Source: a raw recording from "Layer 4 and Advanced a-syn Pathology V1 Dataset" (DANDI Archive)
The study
Alpha-synuclein preformed fibrils, which seed Lewy-like aggregates, were injected into mouse primary visual cortex (V1), and neuronal calcium was imaged there in living mice months later. The collection covers layer 4 (Scnn1a-Cre:GCaMP8s mice) and advanced pathology (Thy1-jRGECO1a mice).

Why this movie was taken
It is one of many runs, a spontaneous-activity run from Thy1-jRGECO1a mouse 1223, 12 months after injection; no visual stimulus is listed. The file does not say whether this mouse received fibrils or was a control. Two-photon imaging shows jRGECO1a, a red calcium indicator in excitatory neurons that brightens when they fire; it does not label aggregates. Left: fluorescence, fixed contrast. Right: same field, rise above each pixel's 30th percentile in this clip, 0% (black) to +33% (white); fine speckle is noise and embossed edges are tissue motion. Acquired at 10 frames/s; raw frames 1966-2565 of 3000, four averaged per frame, so 0.4 s per frame, 0 to 59.6 s. Frames were rigidly aligned (shifts up to 1 px) and smoothed in space and time, so brief or weak events are blunted. Bleaching is uncorrected. Scale and imaging depth are not given; the picture may be rotated or mirrored. The excerpt was not chosen for its content and may be uneventful.

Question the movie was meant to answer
What spontaneous calcium activity, if any, occurs in V1 excitatory neurons of this mouse, where in the field, and when?

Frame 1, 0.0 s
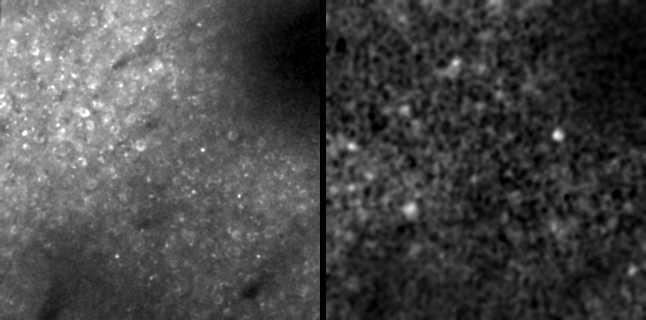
The system is a population of excitatory neurons in the primary visual cortex of a living mouse. When these cells spike, voltage-gated channels admit calcium, which binds jRGECO1a and brightens it. The signal rises quickly and decays over some hundreds of milliseconds, so each flash reports recent firing rather than single spikes. With no stimulus listed, firing should come from recurrent cortical input, thalamic drive and behavioural state. The recording asks how sparse or synchronous that activity is twelve months after injection, though this mouse may be a control and aggregates are not labelled.

Many cell bodies appear as rings because the indicator carries a nuclear export signal and stays out of the nucleus. The compact bright dots are probably indicator accumulated in lysosomes, which is known in Thy1-jRGECO1a mice [PMC6181368], rather than firing cells. Dark streaks are probably blood vessels, and the broad dark corner may be shadow from a larger surface vessel.

At this moment scattered neurons are apparently active while the diffuse tissue signal is already raised, about 8% above its usual level, possibly through activity in the neuropil. The clearest cell, near the dark corner, coincides with a faint ring-shaped soma; another soma-sized rise lies in the dimmer tissue below the brightest cell cluster. A patch beside a vessel could partly reflect motion. Most somata do not stand above the diffuse rise, and one frame cannot tell whether these signals are rising or decaying.

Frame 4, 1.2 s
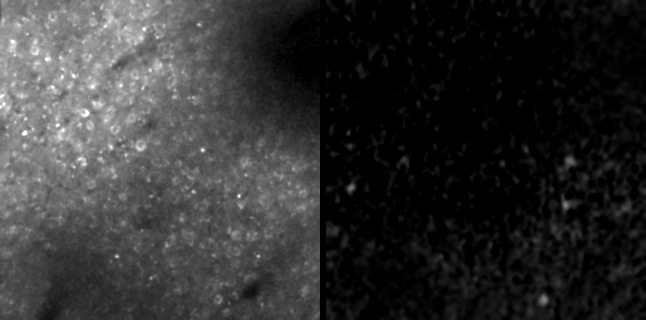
The neurons active at the start fall back toward rest while the wider tissue signal also drops, so the network becomes quieter overall. The soma beside the dark corner and the one below the bright cluster both dim by 0.4 s and are essentially lost in the background by 0.8 s. This suggests the opening signals were the tails of earlier firing, with calcium being pumped out and buffered as jRGECO1a released it.

A different soma, a ring-shaped cell near the vessel in the lower field, emerges by 0.8 s and is still bright at 1.2 s. Another near the field edge is bright at 0.4 s and gone by 1.2 s. This staggered turnover fits sparse, unsynchronised firing.

The diffuse signal falls by about 8%, most in the bright cluster and the tissue just below it and less in the lower field. Rings and compact dots hold nearly the same contrast meanwhile, so the lower-field somata look crisper because haze has thinned, not because focus has changed. A decline in neuropil calcium, in and around the focal plane, is therefore the likelier cause, and the new ring is probably a firing cell.

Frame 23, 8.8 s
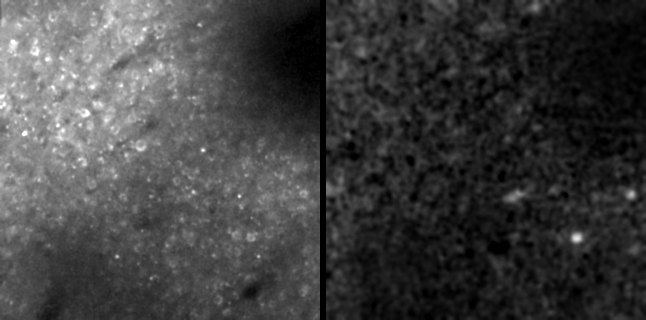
The excitatory population keeps firing sparsely, with different neurons taking turns, while the surrounding tissue signal rises and falls over seconds. One soma brightens below the dark corner at 2.4 s and another within the bright cluster at 3.6 s. Around 4.8 s several scattered somata are up together, the strongest below the bright cluster and near the dark corner. By 5.2–5.6 s these fade and the bright cluster drops to baseline or below, while the lower field stays raised with several somata near the lower vessel and field edge, so activity ends later there. By 6.4 s somatic signals are gone and almost the whole field sits below its usual level. One lower-field soma then peaks at 8.4 s and still stands out at 8.8 s with a second ring-shaped cell, consistent with recent spikes or short bursts. An elongated rise nearby could be a process, neighbouring cells or motion, because the tissue shifts slightly between about 7 and 9 s.

The active cells at 4.8 s coincide with a higher diffuse signal, so shared recurrent or arousal-related input is possible. Rings and compact dots keep their contrast through the 6.4 s trough, which argues against focal drift. The fall looks like a loss of diffuse neuropil light accompanied by a lull in detectable somatic firing.

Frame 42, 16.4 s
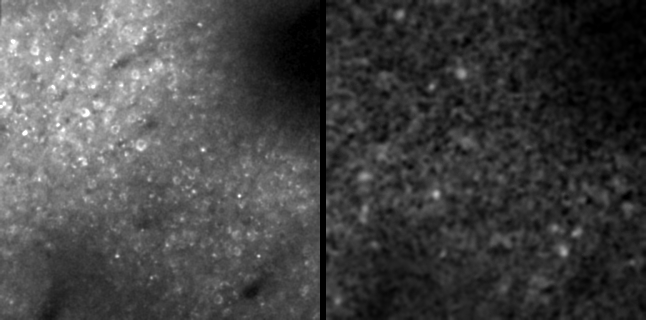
Individual excitatory neurons continue to fire in turn while the field-wide signal swings up and down over a second or two. The two lower-field somata have faded into the background by 10.0 s, fitting calcium clearance after brief firing, while a few neighbouring cells at the edge of the bright cluster are up. Around 11.2–11.6 s other somata near the lower vessel and below the dark corner stand out on a diffuse signal about 9% above its usual level. At 12.4–12.8 s nearly the whole field falls about 5% below that level and no soma clearly stands out. Ring and dot contrast is kept, so this looks like a real lull in neuropil and detectable somatic firing, although weak firing could be missed. Several cells are up again near 14.0 s, but a slight tissue shift leaves embossed edges then, so those rises are less certain.

The best evidence for single-cell firing is a ring-shaped soma within the bright cluster: it is bright at 15.2 s, when the surrounding tissue is low, peaks at 15.6 s and is dimmer by 16.4 s, so it probably fired a burst or repeated spikes. By 16.4 s a few neighbouring lower-field somata are up, one at or beside the cell active at 8.8 s. Shared local input is possible, but one coincidence cannot establish an ensemble.

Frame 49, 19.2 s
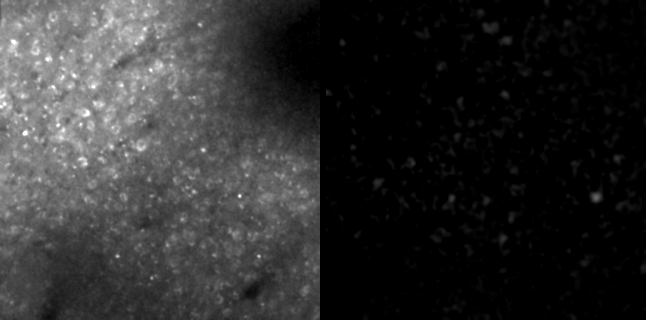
A local group of excitatory neurons below the dark corner fires nearly together, the clearest clustered event so far. The lower-field cells from 16.4 s fade by 17.2 s, while a soma in the bright cluster peaks alone. At 17.6 s two somata below the dark corner are up; by 18.4 s one of them has strengthened and several close neighbours have joined. The tissue between them also brightens more than its surroundings, as expected if their dendrites and axons are active too. Shared local or recurrent input probably recruits them, though a few cells elsewhere are also up, including two neighbours in the bright cluster at 18.0–18.4 s.

By 18.8 s most of the group is dimming, but one soma only then reaches its peak and is still detectable at 19.2 s, so it probably fired later or longer. It matches the position of a cell that was up at 11.6 s.

The diffuse signal falls from about 9% above its usual level at 18.4 s to just below it at 19.2 s. Rings, compact dots and the vessel streak are unchanged through that drop, so axial movement does not explain it. Falling neuropil calcium is the likelier cause, and the group's decay fits its own calcium clearance.

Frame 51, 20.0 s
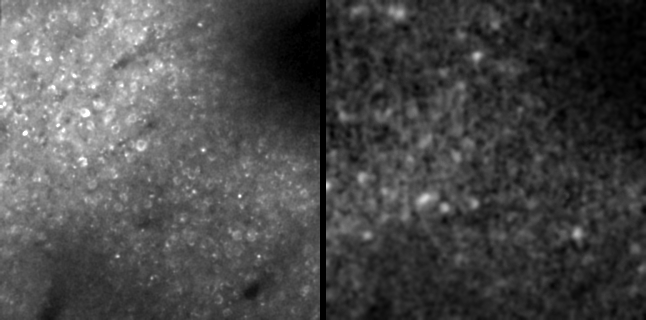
A small group of excitatory neurons below the bright cluster starts firing as the wider tissue signal rebounds. Two neighbouring rises appear faintly there at 19.6 s and strengthen by 20.0 s, one elongated enough to be two touching somata or a soma with its proximal dendrite. Their build-up over successive frames, well above the local background, favours real calcium entry. Other soma-sized rises appear by 20.0 s at the upper edge, near the dark corner and in the lower field, so recruitment is scattered, perhaps by shared input. The soma that outlasted the previous group is lost by 19.6 s, and a ring-shaped cell at the edge of the bright cluster stands out only then.

The diffuse signal climbs by about 8% within 0.4 s, most strongly in the bright cluster and the tissue below it, where the first cells fire. Rings, compact dots and vessel streaks keep their shape and contrast, so refocusing is unlikely. Neuropil activity rising together with the somata is the better explanation.

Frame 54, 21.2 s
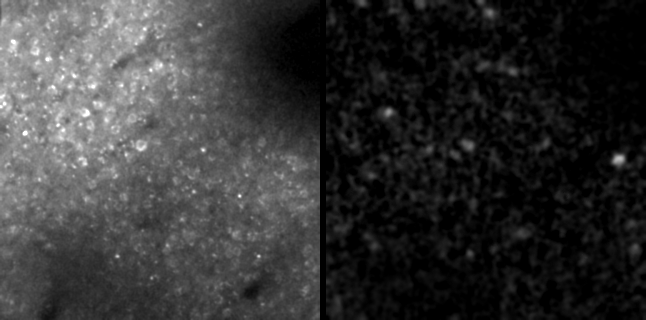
The excitatory network reaches its most widespread recruitment so far, with a dozen or more neurons raised at 20.4 s as the diffuse signal peaks about 14% above its usual level. Within this shared rise individual cells keep different timing. The elongated rise and its smaller neighbour below the bright cluster fade by 20.8 s while the surrounding signal is still high, which favours genuine calcium clearance after firing. A third soma beside them, faint at 20.0 s, peaks at 20.4 s and is lost by 21.2 s. One soma inside the bright cluster and another below the dark corner appear at 20.4 s, strengthen by 20.8 s and still stand out at 21.2 s, so they probably fired later or longer. The latter is probably a member of the group near 18.4 s firing again. The large ring-shaped cell at the cluster's edge stays modestly raised with a close neighbour.

Shared input could recruit these distant cells within a second, but no travelling wave is evident. The field-wide fall by 21.2 s comes as most somatic signals end, and rings and compact dots keep their contrast. Falling neuropil activity therefore explains it better than axial movement.

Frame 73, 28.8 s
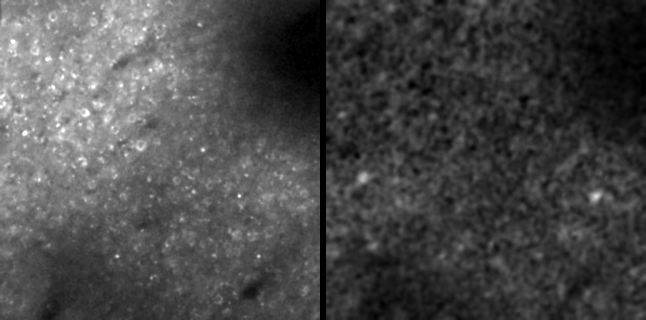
The excitatory population returns to sparse firing by different cells, and the burst seen up to 21.2 s does not continue. Those somata are lost by 22.4 s, when almost the whole field is below baseline. Scattered weaker rises follow, then at 26.4 s one lower-field soma stands out strongly from dark surroundings, good evidence for a local burst of spikes. It is gone by 27.6 s, as calcium clearance predicts, while a weaker soma nearby toward the lower vessel is up at both times, so it probably fired for longer or again. A compact soma in the bright cluster is up at 26.8–27.2 s, also above low surroundings.

At 28.8 s two distant somata are active, one below the bright cluster and one below the dark corner. The first overlaps an elongated rise seen at 23.6 s and absent at 26.4 s, suggesting repeat firing by the same neuron or a close neighbour. The second matches the position of the soma that outlasted the 18.4 s group, so that neuron is probably firing again.

The diffuse signal has also risen by about 7% across most of the tissue since 27.6 s with rings and compact dots unchanged, which favours neuropil input over movement. Most somata do not rise above it, which argues against synchronous bursting of the population.

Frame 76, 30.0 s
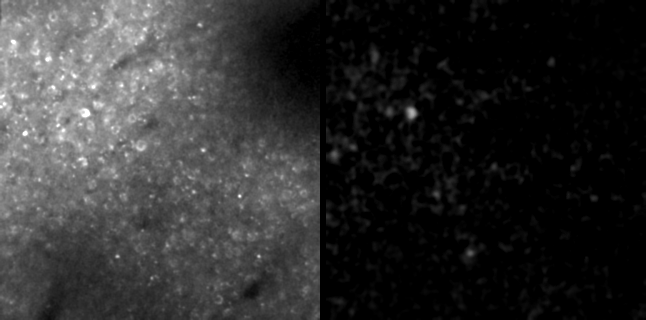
Excitatory neurons continue to fire in relay, and this time two distant cells overlap briefly while following different time courses. The soma below the dark corner, already active at 28.8 s, brightens to a peak at 29.2 s, so it probably added spikes in a short burst. It dims slightly by 29.6 s and is barely detectable at 30.0 s. Meanwhile the soma below the bright cluster is largely lost by 29.2 s, and a cell inside the cluster emerges then and peaks at 29.6 s. That cell also brightens in the raw fluorescence and stays well above its surroundings at 30.0 s, beside a weaker neighbour, which favours real calcium entry.

The diffuse signal declines gently until 29.6 s, then drops by about 5%, least around the bright cluster. Rings and compact dots keep their contrast, so movement is unlikely to drive the drop. The dark-corner cell fades relative to its own neighbourhood, so calcium clearance is the main explanation for its loss. A lower-field soma stands out only at 30.0 s, possibly newly firing. The staggered peaks argue against a population burst.

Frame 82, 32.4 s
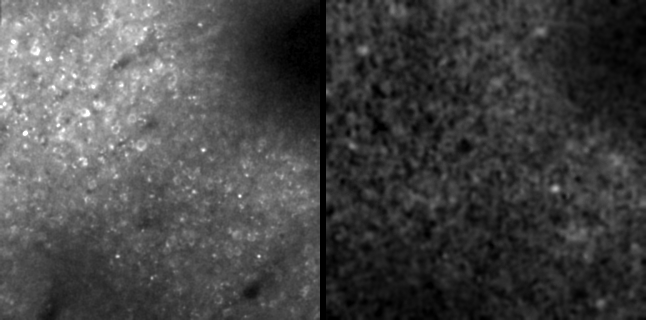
Excitatory firing hands over to different neurons while the field-wide signal drops to a trough and rebounds. The bright-cluster cell that peaked at 29.6 s is lost by 30.4 s and dimmer in raw fluorescence, as calcium clearance predicts, though the field-wide fall exaggerates its loss. The lower-field soma lasts only as a trace at 30.4 s. By 30.8 s nearly the whole field is below baseline, yet rings remain distinct, which argues against simple defocus but does not prove network silence.

New firing is local: a soma below the bright cluster, near the field edge, emerges at 31.2 s and strengthens at 31.6 s with a close neighbour. Both remain high at 32.0 s and largely fade by 32.4 s against a rising background, favouring real calcium clearance. A different soma below the dark corner stands out at 32.4 s.

The diffuse rebound is weaker in the bright cluster, where some cells appear as dark gaps. Added neuropil or out-of-focus light could therefore explain it better than widespread somatic firing.

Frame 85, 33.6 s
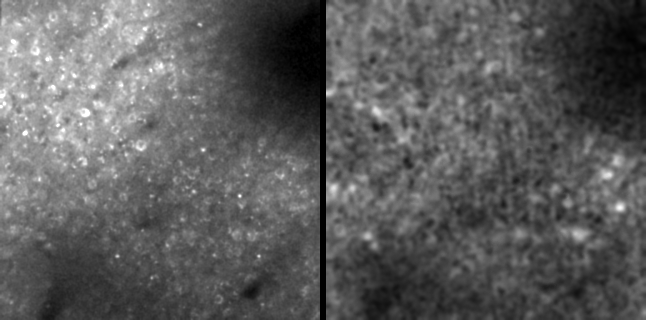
A group of neighbouring excitatory neurons below the dark corner is recruited in sequence, the second clustered burst in this region after the one near 18.4 s. The soma active at 32.4 s fades by 33.2 s, while a broad rise over a pair of adjacent ring-shaped cells builds from 32.8 s, peaks at 33.2 s and dims by 33.6 s. Nearer the dark corner, one cell appears at 32.8 s; two others join by 33.2 s and are stronger still at 33.6 s. Opposite time courses in neighbouring cells favour real calcium entry and clearance, with local recurrent or shared input probably recruiting them.

Smaller groups rise across the field, below the bright cluster, and a cell within the cluster stands out only at 33.6 s. The diffuse signal climbs steadily, reaching the cluster late. Rings and vessel streaks stay largely unchanged, so neuropil activity is more plausible here than in earlier swings, though slight axial drift remains possible.

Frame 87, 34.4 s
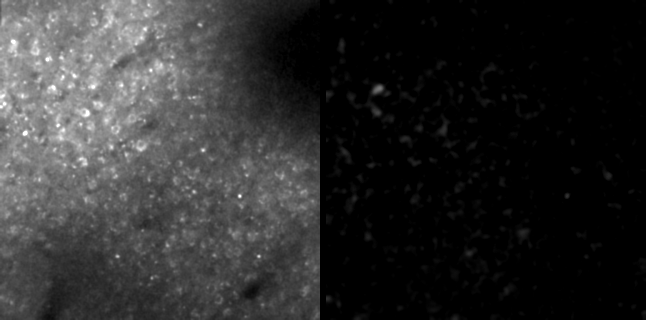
Firing passes to a second excitatory neuron in the bright cluster as the group below the dark corner shuts down. The new cell sits close to the soma that stood out at 33.6 s. It is not distinct then, rises clearly by 34.0 s, and at 34.4 s is the strongest signal left, with its neighbour weaker. That order suggests it fired later or longer, perhaps through shared local input. A dark spot beside the first cell coincides with a bright compact soma that does not share the rise, so it is probably a silent cell within raised neuropil, although slight motion could contribute.

The cells below the dark corner and the lower adjacent pair already dim by 34.0 s, more than the tissue around them, as calcium clearance predicts. Only traces remain at 34.4 s.

The diffuse signal falls by about 16% from 33.6 to 34.4 s, ending just below its usual level. Rings, compact dots and vessel streaks are unchanged through the drop, so axial movement is an unlikely cause. The somata shut down over the same second, so the fall probably reflects the end of a shared bout of neuropil and somatic activity, which strengthens the neuropil reading of the preceding climb.

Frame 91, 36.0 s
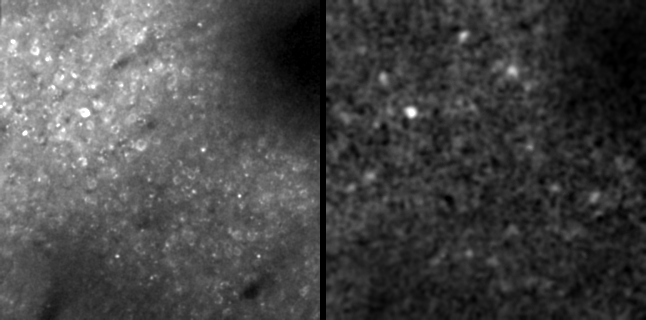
An excitatory neuron inside the bright cluster fires strongly as the field recovers from a deep trough. Its ring-shaped soma is not distinct at 35.6 s, yet by 36.0 s it reaches the top of the display scale and also brightens clearly in raw fluorescence. It matches the position of the cluster cell that peaked at 29.6 s, so the same neuron has probably fired again. Neighbouring rings do not match its rise, so a burst of spikes explains this better than refocusing. Somata near the dark corner and the upper edge, and a weaker one in the cluster, start faintly at 35.6 s and strengthen by 36.0 s, so this scattered recruitment began slightly earlier, possibly through shared input.

The two cells active at 34.4 s are lost by 34.8 s. At 34.8 and 35.2 s almost the whole field sits about 7% below its usual level and no soma clearly stands out, with rings fully in focus. That fits a real lull, though weak firing could be missed. By 36.0 s the field has risen by about 15%. The tissue looks hazier, but rings, dots and the vessel streak keep their contrast, so added neuropil signal explains the rebound better than axial movement.

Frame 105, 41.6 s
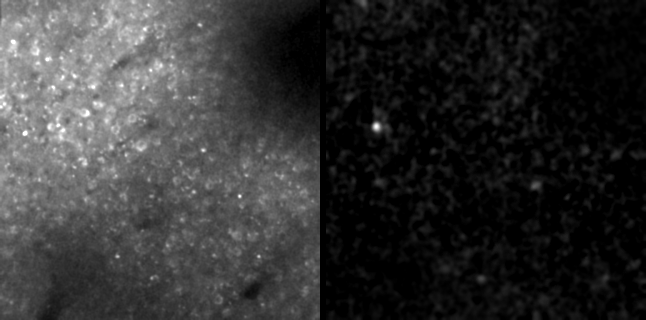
The excitatory neuron in the bright cluster extends its burst, then clears its calcium, and sparse firing passes to other cells. Its soma is even more strongly raised at 36.8 s, falls to a trace by 38.0 s and is lost by 38.8 s, far more than the surrounding tissue drops. Below the dark corner, the soma that peaked at 29.2 s is up again at 36.4–37.6 s. A soma at the edge of the dark corner, faint at 38.8 s, stands out strongly at 39.2–39.6 s while the diffuse signal drifts gently down, and is gone by 40.8 s, good evidence for its own brief burst.

Other cells probably fire again too. The weaker cluster soma from 36.0 s reappears at the same position at 40.8 s, stronger than before, and a mid-field soma active at 38.0 s is up again at 41.6 s. Another cluster cell, up at 26.8 s and weakly near 37.6 s, fires strongly at 41.6 s and brightens in raw fluorescence.

After peaking about 11% above its usual level at 36.4 s, the diffuse signal declines slowly and by 41.6 s is close to that level. Rings and compact dots keep their contrast, so axial movement need not be invoked. These isolated peaks show no population burst.

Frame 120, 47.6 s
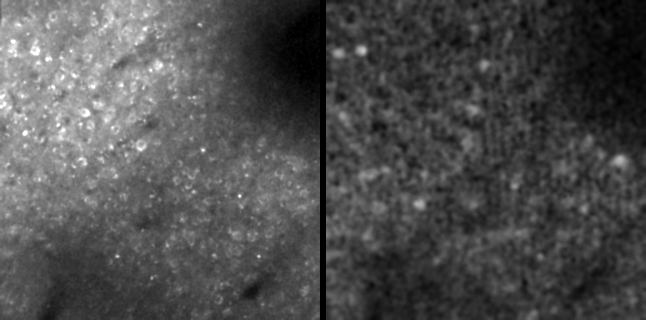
The network ends a quiet stretch with scattered neurons firing on a large field-wide rise. The bright-cluster cell that peaked at 41.6 s is weaker at 42.4 s and lost by 43.6 s, as calcium clearance predicts. Only weak, isolated somata stand out at 43.6 and 44.8 s, while most of the tissue is near its usual level.

One soma in the upper part of the bright cluster probably fires repeatedly: it is up at 42.4 and 45.6 s, undetectable at 46.4 s, and raised again at 47.6 s beside a neighbour that appeared slightly earlier. Other cells rise with it at 47.6 s, notably a broad signal below the dark corner, at the position of the soma active at 20.8 s, and a soma below the bright cluster. Shared input may recruit these distant cells.

The diffuse signal also rises about 6% by 45.6 s, returns to its usual level by 46.4 s and climbs to about 9% by 47.6 s. Rings and compact dots keep their contrast throughout, so neuropil activity explains this better than axial movement. Few somata exceed the background, so most cells are not visibly bursting.

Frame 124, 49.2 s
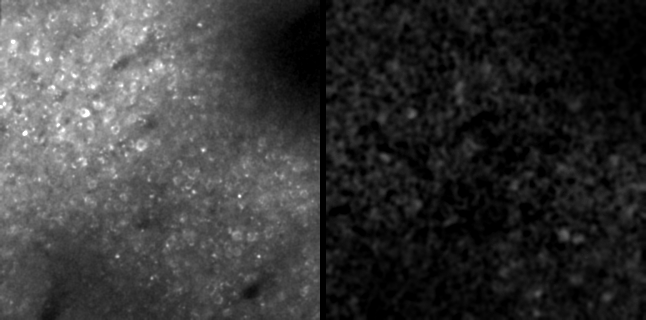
The excitatory network reaches one of its most widespread bursts so far, though most somata remain below threshold for detection, and then falls quiet within about a second. The upper bright-cluster soma hits the top of the display scale at 48.0 and 48.4 s and brightens in raw fluorescence, while its 47.6 s neighbour is already lost, so their firing separates. The signal below the dark corner sharpens into one strong compact soma at the position of the cell active at 20.8 s, so that neuron probably joins both of the widest bursts. Below the bright cluster, one early cell fades into a diffuse rise as several others strengthen together, so shared input probably recruits distant cells at slightly different times.

A lower-field soma joins only at 48.4 s, outlasts most others at 48.8 s and is faint at 49.2 s, when the adjacent ring-shaped cell is about as bright.

The diffuse signal peaks with the somata, about 13% above its usual level at 48.0 s, and falls to about 3% by 49.2 s. Rings and compact dots keep their contrast through the fall, so neuropil and somatic activity probably rise and end together, without axial movement.

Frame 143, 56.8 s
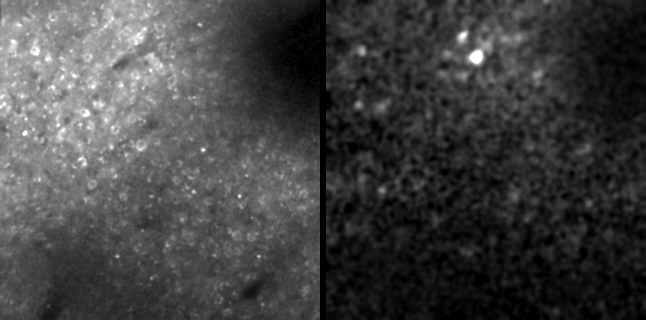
The excitatory network stays relatively quiet for several seconds after the burst, then two neighbouring neurons in the upper bright cluster fire strongly together. During the lull, cells take turns: at 50.4 s one lower-field soma and a pair near the field's edge stand out. Only traces remain by 51.6 s, as calcium clearance predicts. A different soma near the lower vessel peaks at 52.4 s and is still up at 52.8 s, and one at the cluster's lower margin is up at 54.4 s.

At 55.6 s practically the whole field is about 8% below its usual level and no soma clearly stands out, yet rings remain distinct, which fits a real lull, though weak firing could be missed. The two cells beside the upper vessel streak already stand out at 56.4 s, before the diffuse signal has recovered, and by 56.8 s far exceed their surroundings. The stronger one saturates the display and brightens in raw fluorescence, favouring bursts of spikes, probably with shared local input. It matches a cell that was up at 20.4 s. Weaker somata rise elsewhere in the cluster.

As at 36.0 s, strong firing follows a deep trough. Rings, compact dots and the vessel streak stay unchanged, so axial shift is not evident. A change in arousal or recurrent drive could explain the sequence, but behaviour is not recorded here.

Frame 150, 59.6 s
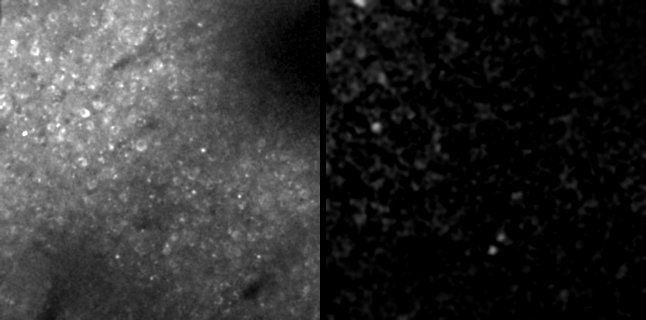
The two neighbouring neurons beside the upper vessel streak end their bursts at different times, then firing passes to other cells during a quiet, low-signal phase. The weaker partner dims by 57.2 s and is lost by 57.6 s, while the stronger soma still saturates the display. It falls steeply by 58.4 s and leaves only a trace at 58.8 s, as calcium clearance predicts, though a field-wide drop exaggerates the fall. Two weaker cells nearby join at 57.2 s, so shared local input remains plausible, and another soma toward the outer side of the cluster peaks at the same time.

A bright-cluster soma at the position of the cell that fired at 41.6 s is faint at 58.4 s, strong at 58.8 and 59.2 s, and dimmer at 59.6 s. Two adjacent lower-field cells stay up through those last three frames, good evidence of local firing in low surroundings. At 59.6 s a soma at the upper edge brightens. Compact dots lose a little contrast at 58.8–59.2 s, so slight movement may contribute to the softer rings at the end.

Overall, the minute shows sparse, staggered firing with brief clusters, much of it riding on field-wide rises; fibril effects cannot be inferred.

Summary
Excitatory neurons in V1 admit calcium when they spike, and jRGECO1a reports it as somatic brightening that fades as calcium is cleared. Over this minute, usually only a few cells were detectably active at a time, and activity passed among separated neurons. Most somatic signals lasted about one to two seconds, though smoothing and indicator kinetics blur the spike timing.

Neighbouring cells below the dark corner were recruited together around 18.4 s and in sequence at 32.8–33.6 s. Scattered cells rose most widely at 20.0–21.2 s and again at 47.6–48.8 s. Strong firing in single bright-cluster cells came at 36.0–37.2 and 41.6 s, and two neighbours there fired together from 56.4 s. Local recurrent or shared input probably links such groups.

A diffuse signal rose and fell across nearly the whole field every few seconds. It peaked 13–14% above its usual level at 20.4, 33.6 and 48.0 s, and fell 5–9% below it near 6.8, 12.8, 22.8, 30.8, 34.8 and 55.6 s. Ring and lysosome-like dot contrast barely followed these swings, so focus, tissue movement or laser power are unlikely to drive them. Neuropil calcium in and around the focal plane is the likelier source. In anaesthetised Thy1-GCaMP6f mice, neuropil calcium follows the local field potential [PMC9950142].

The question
Largely answered. Spontaneous activity is clearly present: sparse, staggered somatic transients in the bright cluster, the dimmer tissue below it, the lower field and the region below the dark corner. The best evidence is isolated somata rising far above their surroundings at 26.4, 29.6, 36.0–37.2, 39.2–39.6, 41.6, 48.0–48.4 and 56.8–58.0 s. The two lower-field neighbours at 58.8–59.6 s are active while most tissue is low. No burst recruits most visible somata.

Field-wide co-modulation is supported: detectable somata were about ten times more numerous when the diffuse signal was high than when it was low. Its cause is unresolved, because no electrical or behavioural record accompanies the clip. Slight tissue movement makes rises near 7–9, 13–14 and 59 s less certain. Weak or brief events may be missed, and the dark corner is poorly sampled. Spike counts, active fractions and any fibril effect cannot be determined.

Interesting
1. Several neurons appear to fire repeatedly. One bright-cluster soma is up at 26.8, 41.6 and 58.8–59.6 s, and another at 29.6 and 36.0–37.2 s. A soma below the dark corner is up at 11.6, 18.8, 29.2 and 36.4 s, and a second there at 20.8 and 48.0 s. This could reflect higher excitability or preferred input. Confidence is high that each position recurs, low for the cause. Motion-corrected traces over all 3000 frames and repeat sessions would test it.

2. Neighbours below the dark corner were recruited near 18.4 and 33.2 s with only partly shared membership. The soma nearest the dark corner and the lower pair probably joined both, while at least two others joined only one. This weakens the idea of one fixed ensemble and fits variable recruitment by shared local input. Confidence is moderate for clustering and partial overlap, low for cause. Neuropil-corrected correlations against time-shuffled traces would test it; holographic stimulation of single members could test coupling.

3. Somatic firing and the diffuse signal rise together, and strong single-cell firing followed two of the six deep troughs (34.8–36.0 and 55.6–56.8 s). Slow shared cortical or arousal drive could produce this. Confidence is moderate for the co-modulation and low for a trough-then-burst rule. Simultaneous local field potential, pupil and locomotion recordings, with a calcium-independent reference fluorophore, would test it. Elsewhere, striatal fibril seeding raised spontaneous activity in mouse somatosensory cortex [PMC8643497], but this clip, with treatment unknown, cannot test that.

